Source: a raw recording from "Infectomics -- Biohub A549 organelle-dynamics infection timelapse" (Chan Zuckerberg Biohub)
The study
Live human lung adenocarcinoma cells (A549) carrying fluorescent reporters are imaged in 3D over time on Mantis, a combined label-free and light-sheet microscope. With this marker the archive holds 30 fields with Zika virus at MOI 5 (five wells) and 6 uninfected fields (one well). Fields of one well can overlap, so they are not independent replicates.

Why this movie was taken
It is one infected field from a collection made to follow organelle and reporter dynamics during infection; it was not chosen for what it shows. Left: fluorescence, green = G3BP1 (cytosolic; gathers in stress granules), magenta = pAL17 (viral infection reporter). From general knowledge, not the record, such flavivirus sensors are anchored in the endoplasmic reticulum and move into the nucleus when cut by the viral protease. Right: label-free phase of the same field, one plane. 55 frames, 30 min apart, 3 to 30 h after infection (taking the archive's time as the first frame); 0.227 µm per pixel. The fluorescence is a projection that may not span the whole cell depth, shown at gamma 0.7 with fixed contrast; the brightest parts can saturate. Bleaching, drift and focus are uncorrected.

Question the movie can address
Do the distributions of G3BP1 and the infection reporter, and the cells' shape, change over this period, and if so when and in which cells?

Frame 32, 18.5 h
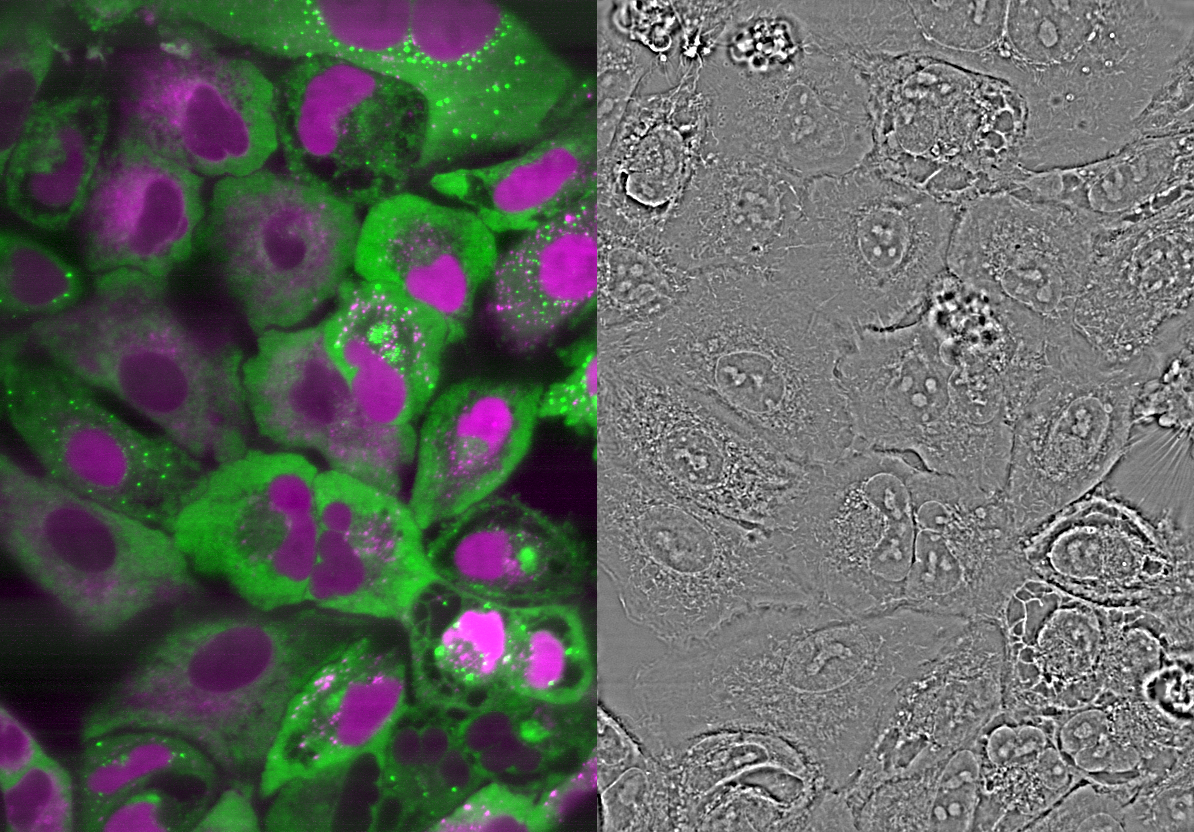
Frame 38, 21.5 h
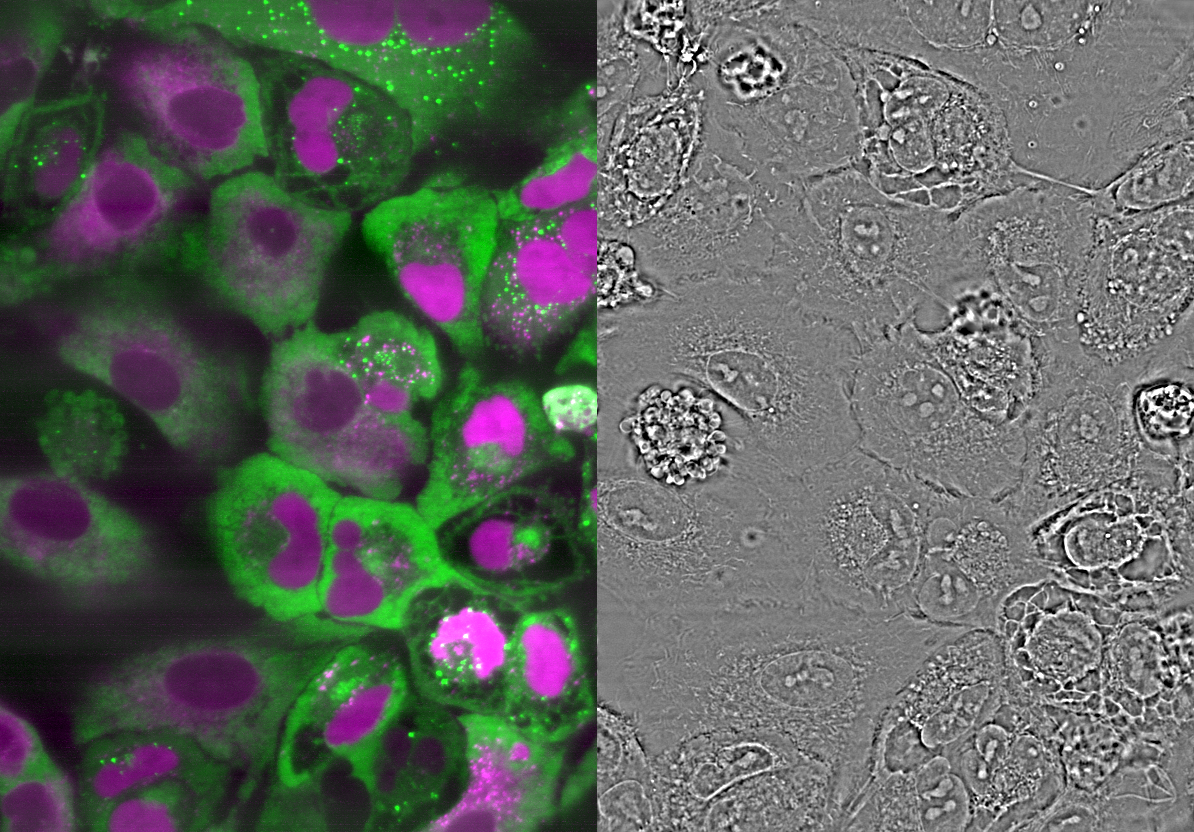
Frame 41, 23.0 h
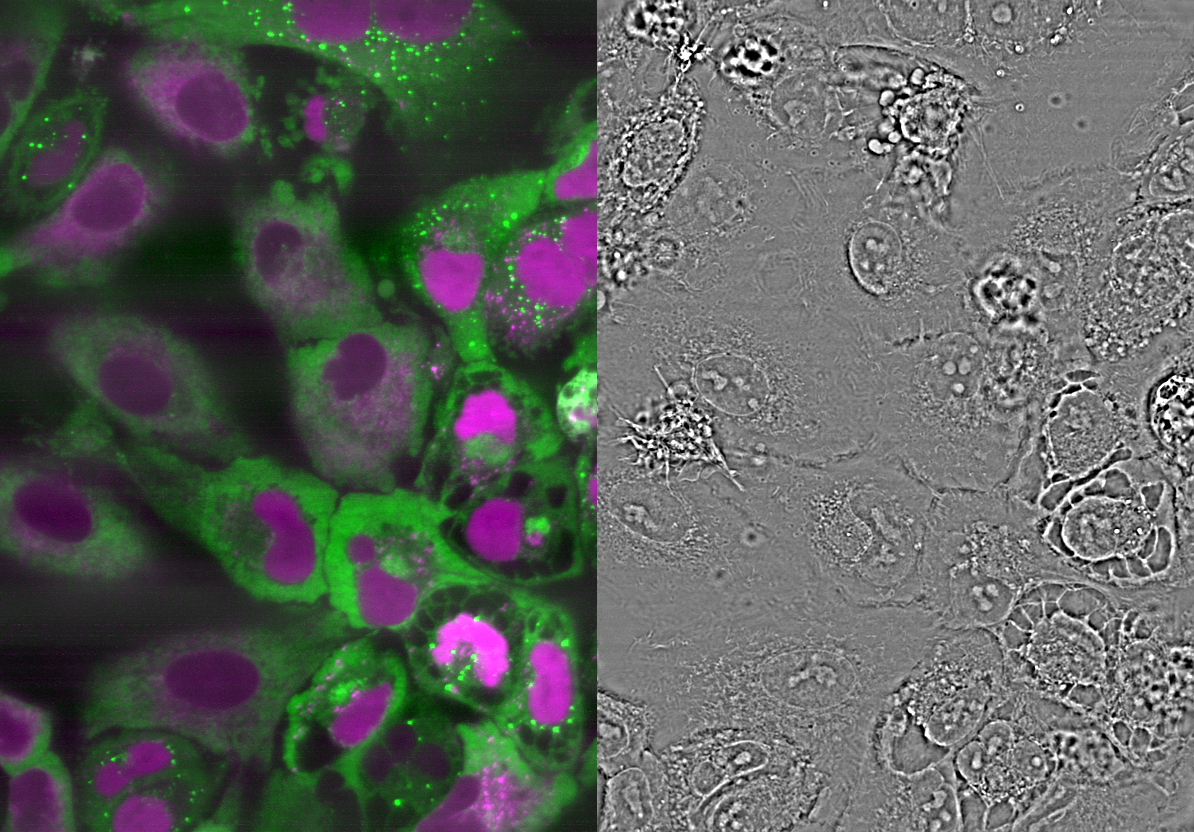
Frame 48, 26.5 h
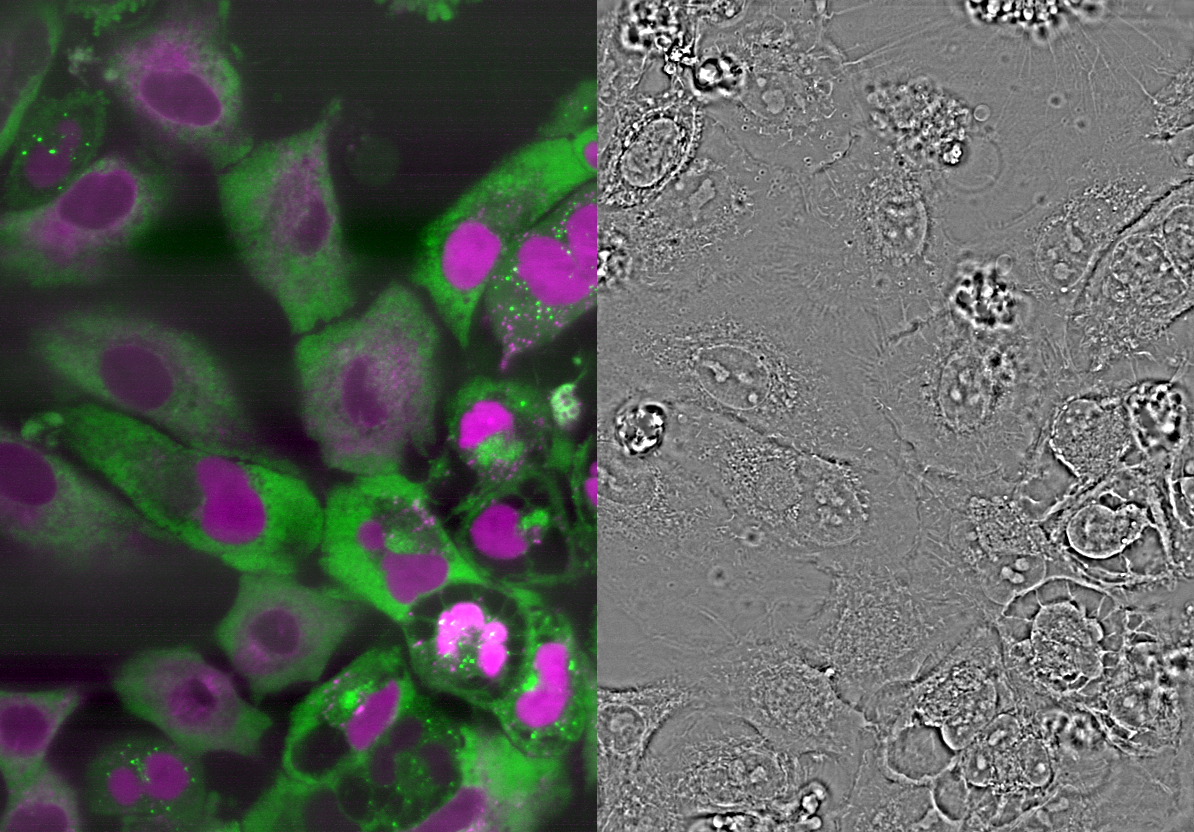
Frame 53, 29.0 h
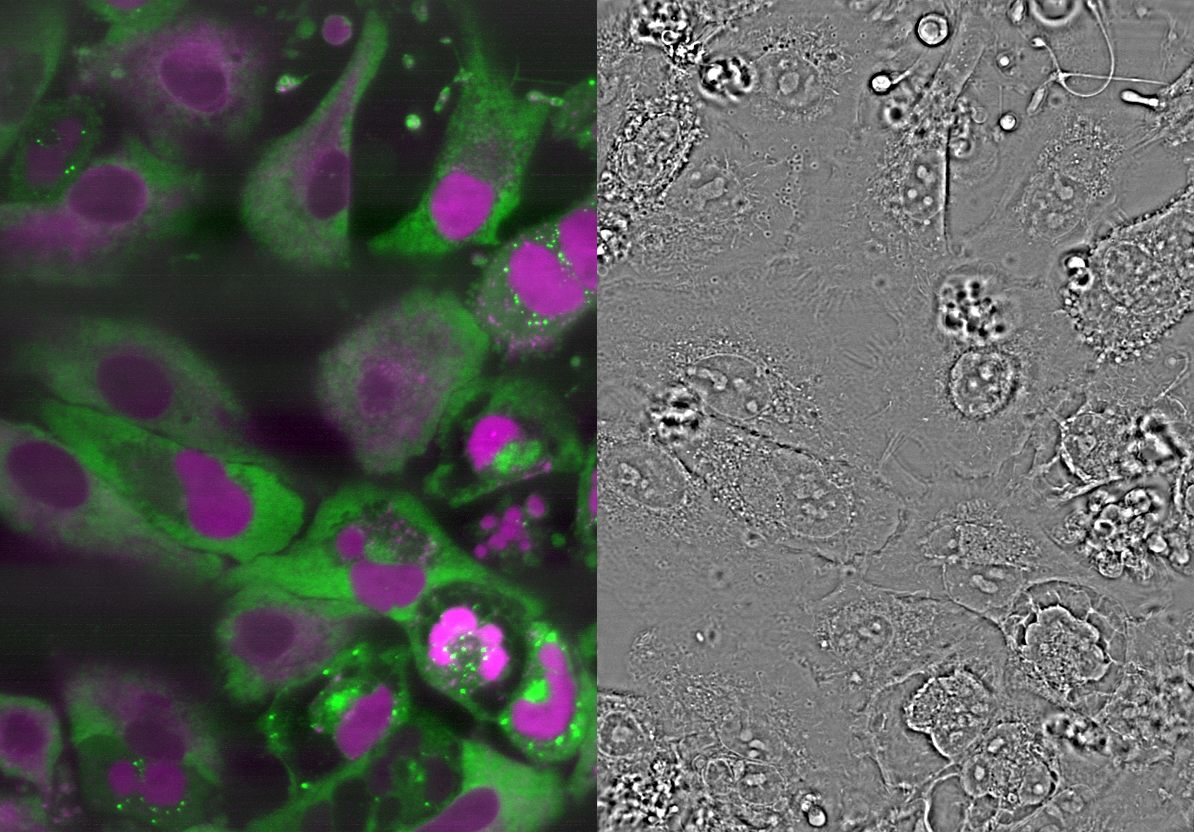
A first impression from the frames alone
Loss of a juxtanuclear G3BP1 body comes before death in three cells. Seen: all three build a single G3BP1-rich mass beside the nucleus. In the centre cell it breaks into grains at 18.0 h and the cell shrinks and fragments by 21.5-22 h. In the top cell it disperses by 18.5 h and the cell blebs by 23.0 h. In the lower-right cell it fades between 26.5 and 28.0 h and the nucleus fragments by 29.0 h. The lower first-division daughter keeps its G3BP1 pool and is alive at 30 h. Inference: body integrity, unlike scattered granules, may report a viable replication or stress state, and its collapse may precede commitment to death by about 1-4.5 h. Three cells, picked after the fact. The right-edge cell, which shows a bright G3BP1 clump just before retracting at 18.5 h, is a possible exception.

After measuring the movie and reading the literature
Protein cluster breakup sometimes precedes Zika-infected cell death
In 7 of 24 Zika-infected cells that I followed by eye, a clump of the protein G3BP1 beside the nucleus broke up and the cell died 1.5 to 6 hours later, but at least four cells died with the clump still present and at least three lived more than 8 hours after losing it.

Needed but not available: blind scoring, viral-RNA and death markers, and body-free infected cells as a comparison. The test I could run, loss as a predictor of death, was not significant. What follows is description plus a weak association.

Late in Zika infection some A549 cells gather G3BP1 into one body beside a dented, reporter-filled nucleus. I saw such bodies in 5 of 5 infected fields opened and in none of five frames of one uninfected field. Their position suits the perinuclear replication compartment of live Zika-infected cells (PMC10754076), and G3BP1 has been placed on Zika dsRNA sites in fixed cells (PMC6613768). The identity is inferred.

The three sequences are real. The centre body breaks into grains, which remain bright, about 4 h before death; the top body, already fading, halves in one frame 4.5 h before blebbing; the lower-right body drops from 0.575 to 0.222 1.5 h before nuclear fragmentation. Three C6 cells repeat the order, 2.0-3.5 h before death, and one D5 cell does so less clearly.

The inference that body integrity reports viability does not hold as a rule. Of 13 deaths among 24 hand-scored cells, 7 followed breakup, 4 came with the body clearly present and 2 were ambiguous. Of 10 cells that lost the body, 3 lived 8.5 to about 16 h, to the movie's end; two more, set aside as unclear, also seem to survive. One D5 cell lost and regained its body. The death rate is 2.8 times higher after loss (p=0.07; cell-level p=0.24), and 1.6 times (p=0.49) without the three discovery cells. Among 16 measured cells, five bodies fell to 0.54 or less in one frame; four of those cells died within 4.5 h and one survived.

Cause is untested. Vacuoles change at the same step in some cells, but a rise of cytosolic G3BP1 is clear in only two of six large-body breakups, so release to the cytosol is not general.

Could the data handling produce this? Steady neighbours and no field-wide jump argue against focus, bleaching or spliced frames. The projection may miss depth, so a body moving out of range could mimic slow fading; grains left in place argue against this for the three named cells. Clipping understates some falls and could hide loss in saturated bodies. Only the raw z-stacks would settle it.

New, as far as my searches go, is live timing of breakup in relation to death, with its exceptions. Blind scoring of all 30 fields with viral and death markers would decide its worth.

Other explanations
1. Breakup is part of a dying process already under way (volume, ions, ATP, protease), not a switch. For: vacuole change at the same step in main centre (close) and main top (open). Against or neutral: cytosolic G3BP1 clearly rises in only 2 of the 6 cells with large-body breakup (main centre, C6-D, where it was already rising), is flat or slightly up in main top and C6-E, and falls in main lower-right; vacuoles there were unchanged. About 50%; not separable from the main account.
2. Coincidence among cells that are dying anyway. For: p=0.07, 0.24 and 0.49 in the unselected, cell-level and discovery-excluded tests; no body-free comparison. Against: 4 of 5 measured abrupt falls end in death within 4.5 h. About 40%.
3. Stress granule or aggresome and not a replication compartment. For: scattered round granules coexist; no viral marker. Against: single nucleus-indenting body, stable for at least 16.5 h in B6-A. About 25%.
4. Body moves out of the projected depth. For: projection may not span the cell; gradual fades (C6-C) could be this. Against: grains remain at the same place in main centre, top and lower-right. About 10% for the abrupt cases, higher for slow fades.
5. Shared environmental pulse. For: C6-D and C6-E fall in the same interval, main centre and top one frame apart. Against: other times in other fields; the lower-right body grows while the centre one breaks. About 10%.

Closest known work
Nearest: PMC6613768 (opened in passages): fixed Huh7 cells, ZIKV; G3BP1 colocalises strongly with dsRNA and co-sediments with replication complexes. Same: G3BP1 at Zika replication sites. Left as new: live timing of breakup and its loose order with death.
PMC10754076 (opened in passages): live ZIKV-infected HeLa cells converge ER into one perinuclear main replication compartment by about 28 h. Same: perinuclear body growing live. Differs: ER marker; the passages I read do not cover breakup or death.
PMC10830107 (opened in passages): G3BP1-dependent condensation of viral RNA correlates with disruption of replication organelles. Differs: no death timing in the passages read.
PMC9640912 (opened in passages): protease and ER reporter in live DENV-infected cells. Differs: no G3BP1; I found nothing on collapse or death in the passages returned.
PMC8857493 (not opened, abstract only): VCP-NPL4 and stress-granule disassembly in flavivirus infection.
PMC9555206 (not opened, abstract only): ZIKV vacuoles as a paraptosis sign in neural progenitors.
PMC5498545 (not opened, abstract only): rabies factories vanish on hypotonic shock.

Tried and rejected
Automatic blob counts failed to separate infected (14-49) from control (19-37) fields because they pick up ordinary cytosol beside nuclei; no automatic prevalence is claimed.
Rejected: every death follows breakup (4 clear intact-body deaths). Rejected: breakup commits a cell to death (3 clear survivors, 2 more unclear).
Dropped from the first version: "6 of 6 large abrupt collapses die". That class was chosen after looking, partly by eye; it left out B5-D (one-step fall to 0.49 of its previous value, survived) and C6-C (bright body 0.90, slow fade, survived). The measured count is 4 of 5.
Caveats on measurements: clipping hides the true fall in main centre, C6-A and C6-D; C6-A's breakup at f27->28 is by eye, its largest measured step being 0.85 at f28->29. B5-A's body dims 0.87->0.67 over its last measured frames, and D5 lower's 0.77->0.44, so "intact" there is a matter of degree. 8 of 24 cells, including the C6 crescent cell and D5-B, were scored by eye only.

